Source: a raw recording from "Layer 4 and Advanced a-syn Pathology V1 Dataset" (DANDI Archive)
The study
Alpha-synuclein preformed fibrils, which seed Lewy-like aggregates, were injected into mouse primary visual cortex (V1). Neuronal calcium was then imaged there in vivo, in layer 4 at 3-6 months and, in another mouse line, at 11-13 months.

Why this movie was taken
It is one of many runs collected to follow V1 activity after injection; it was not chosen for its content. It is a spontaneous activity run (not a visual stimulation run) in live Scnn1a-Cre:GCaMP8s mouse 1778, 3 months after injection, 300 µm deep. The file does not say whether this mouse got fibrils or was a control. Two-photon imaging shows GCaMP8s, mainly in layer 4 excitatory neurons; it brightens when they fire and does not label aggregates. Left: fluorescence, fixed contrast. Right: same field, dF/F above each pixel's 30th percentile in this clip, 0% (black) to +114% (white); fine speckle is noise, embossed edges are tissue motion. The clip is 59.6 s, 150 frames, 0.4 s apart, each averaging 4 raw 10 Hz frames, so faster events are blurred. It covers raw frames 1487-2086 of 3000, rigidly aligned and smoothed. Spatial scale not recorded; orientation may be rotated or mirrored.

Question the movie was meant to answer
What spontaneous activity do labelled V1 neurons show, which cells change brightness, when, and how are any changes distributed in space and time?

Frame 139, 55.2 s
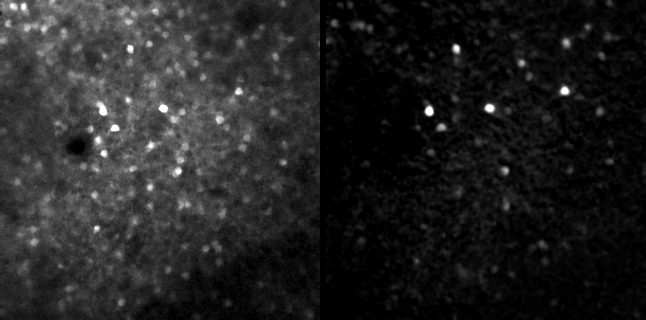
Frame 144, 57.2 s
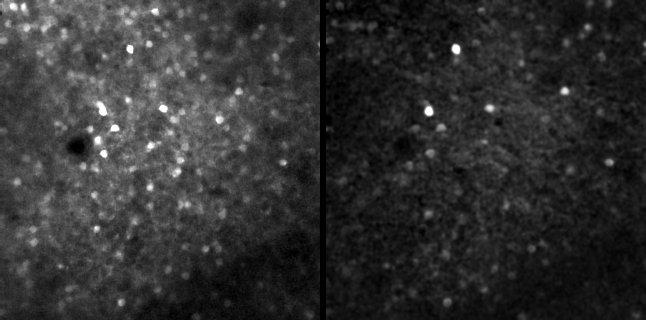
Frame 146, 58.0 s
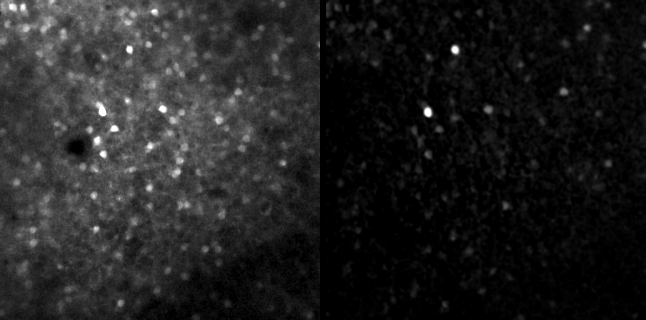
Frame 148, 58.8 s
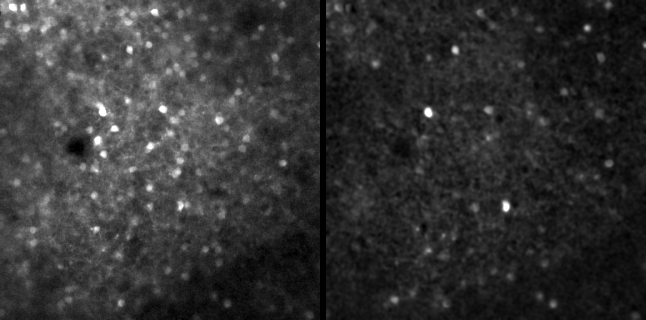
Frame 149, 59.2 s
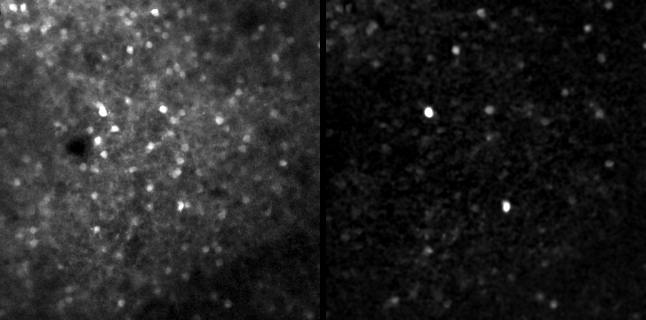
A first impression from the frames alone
A process spot may light up before its soma surges. At 54.4 s (frame 137) the upper-field soma is only moderately raised, while a small compact spot just below it looks at least as bright. By 55.2 s the soma has surged and the spot is the weaker of the two. Further faint spots line up below it, toward the cell right of the top cell, and some persist to about 57.6 s. If soma and spots belong to one neuron, a local dendritic calcium event may precede somatic spiking, the reverse order of the back-propagation proposed for the 4.0 s burst. Dendritic spikes are established in cortical neurons, but assigning these spots to this cell is inference. Dark spots at 54.0 s show a depth shift at about this time, which could have exposed a process or a second small soma. The order rests on one or two averaged frames.

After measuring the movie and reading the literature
Tiny spot brightens just before neighbouring cell body
In one of ten brightenings of a mouse visual-cortex neuron, a spot about half as wide as a cell body peaked one frame (0.4 s) before the neuron surged, but nothing in the recording shows that the spot belongs to that neuron.

The main evidence against the dendritic story comes first: the spot leads the soma in 1 of 10 soma rises, and outside this event the two change best together, not in sequence. The tests that would identify the spot (unaveraged 10 Hz frames, a z-stack, a traced connection) could not be run.

The first reader saw a small bright spot beneath an upper-field neuron before that neuron surged, and suggested a dendritic calcium event. The spot and the order are real in this event. The spot climbs from 55 to 98 to 197 units between 53.6 and 54.4 s while the soma stays at 199-258; at 54.8 s the soma doubles to 533 and the spot is already falling. Glow from the soma does not explain it: other positions at the same distance stay dark, and after removing soma and neuropil contributions the spot stands 13.6 noise units high. Its core is about 3.5 pixels wide against 5-7 for cell bodies, so a process is plausible. Depth motion is weaker: the most similarly displaced frames show 12-79 against 212, though no frame matches closely.

The supporting 'line of spots' largely fails. Its two lower members are ordinary cells with their own histories, and light along the gap is not distinguishable from random placements apart from one small bump.

Whose spot is it? The neuron had been active since about 40 s, and its earlier strong bouts left the spot dim, although spikes should invade a nearby dendrite (established knowledge). A dim, cell-sized object sits almost at the same place. Eight other active regions of 145 rose over the same frames, so the spot may be one more member of a staggered burst; 48% of active regions have an active neighbour within 13 pixels. In favour of one cell, spot and soma rose together at 12.4 s, are coupled at zero lag, and fade together; spill-over or motion could contribute.

I put a separate structure at about 45%, a process of this neuron at 35% (truly leading: 20%), a depth effect at 15%, and other artefact below 5%. Similar leads preceded 3 of 105 onsets, the target included, against 2 of 315 random times: too few for a pattern. The other movies of this mouse show different fields.

The record says nothing about it and no source paper was found. Dendritic plateaus preceding somatic ones are described in slices including layer 4 stellate cells; only an in vivo example would be new. Four-frame averaging limits the lead to one frame, and a single plane allows overlap.

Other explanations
1. A process of this same neuron: about 35%, of which about 20% for a dendritic calcium event truly leading the somatic burst. For: process-like width, zero-lag coupling, joint rise at 12.4 s, spot first by one frame. Against: 1 of 10 rises; weak spot in earlier strong somatic bouts, although back-propagating spikes should invade a proximal dendrite (established knowledge); the soma was already active (199-258) beforehand; no traced connection; a 0.4-s bin is far longer than normal dendrite-to-soma delays.
2. Depth shift exposing a process or second cell: about 15%. For: frames 136-138 most resemble motion frame 109 (structural correlation 0.33-0.42), when the spot was slightly raised (68). Against: that and the other most similar frames show 12-79 versus 212 at frame 137; a fit on 10 structural components plus soma and neuropil leaves +159 (training SD 12, overfitted, so indicative). The best match is only 0.36 for frame 137, so a depth never otherwise visited is not excluded.
3. Blur, ghosting or spill-over: under 5%, by the ring and ghost controls.

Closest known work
Nearest: PMC4166350 (opened, passages): slices of spiny neurons including 11 layer 4 stellate cells; dendritic plateau potentials of hundreds of ms, with the somatic plateau rising after the dendritic onset. Same: order, and cell class if the dendritic reading holds. Differs: voltage and evoked glutamate in slices, identified connected dendrites. Left as new: at most one in vivo calcium example, with identity unproven.
PMC6974354 (opened, passages): soma and apical dendrite GCaMP6s in awake mouse V1 layer 5; tuft events nearly always accompany somatic events, branch-specific events are rare and small, about 40% of somatic events attenuate toward the tuft. Same: area, calcium imaging. Differs: layer 5 apical dendrite, semi-simultaneous imaging of known compartments.
PMC6664352 (opened, passages): review of interpreting soma and dendrite calcium signals, including neuropil contamination and back-propagation.
PMC8643497 (opened, passages): fibril-seeded mice, raised spontaneous activity and synchrony in layer 2/3 somatosensory cortex; passages read report no dendrite-soma timing.
PMC5686812 (not opened; abstract only): soma, dendrite and spine calcium in Alzheimer-model motor cortex.

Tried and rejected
Lead survey around cell onsets, main movie: a spot 11 px away rose by at least 100 units in the two frames before 3 of 105 onsets (one is the target, so the test detects it), against 2 of 315 random times; too few to claim a pattern.
Earlier pairwise surveys in six movies: the strict one gave lag-1 pairs 3 vs 1.5 expected in main, p=0.18, none elsewhere, but missed the known case, so its null does not count. The loose one finds both target peaks but 15 px apart, just beyond its 14-px limit; 1,000-1,260 mostly noise events per movie and a lag-2 excess in five of six movies make it unusable.
Partial-correlation maps show distant burst cells, no traceable process.
Projection, averaging and excerpting: each frame averages four raw frames, so the lead could be anything from about one raw frame to under 0.8 s; within-frame movement could smear objects, but the ghost check does not show a matching double. The field is one optical plane, so objects just above or below can overlap. The 59.6-s excerpt contains only this one event; the rest of the run was not seen.

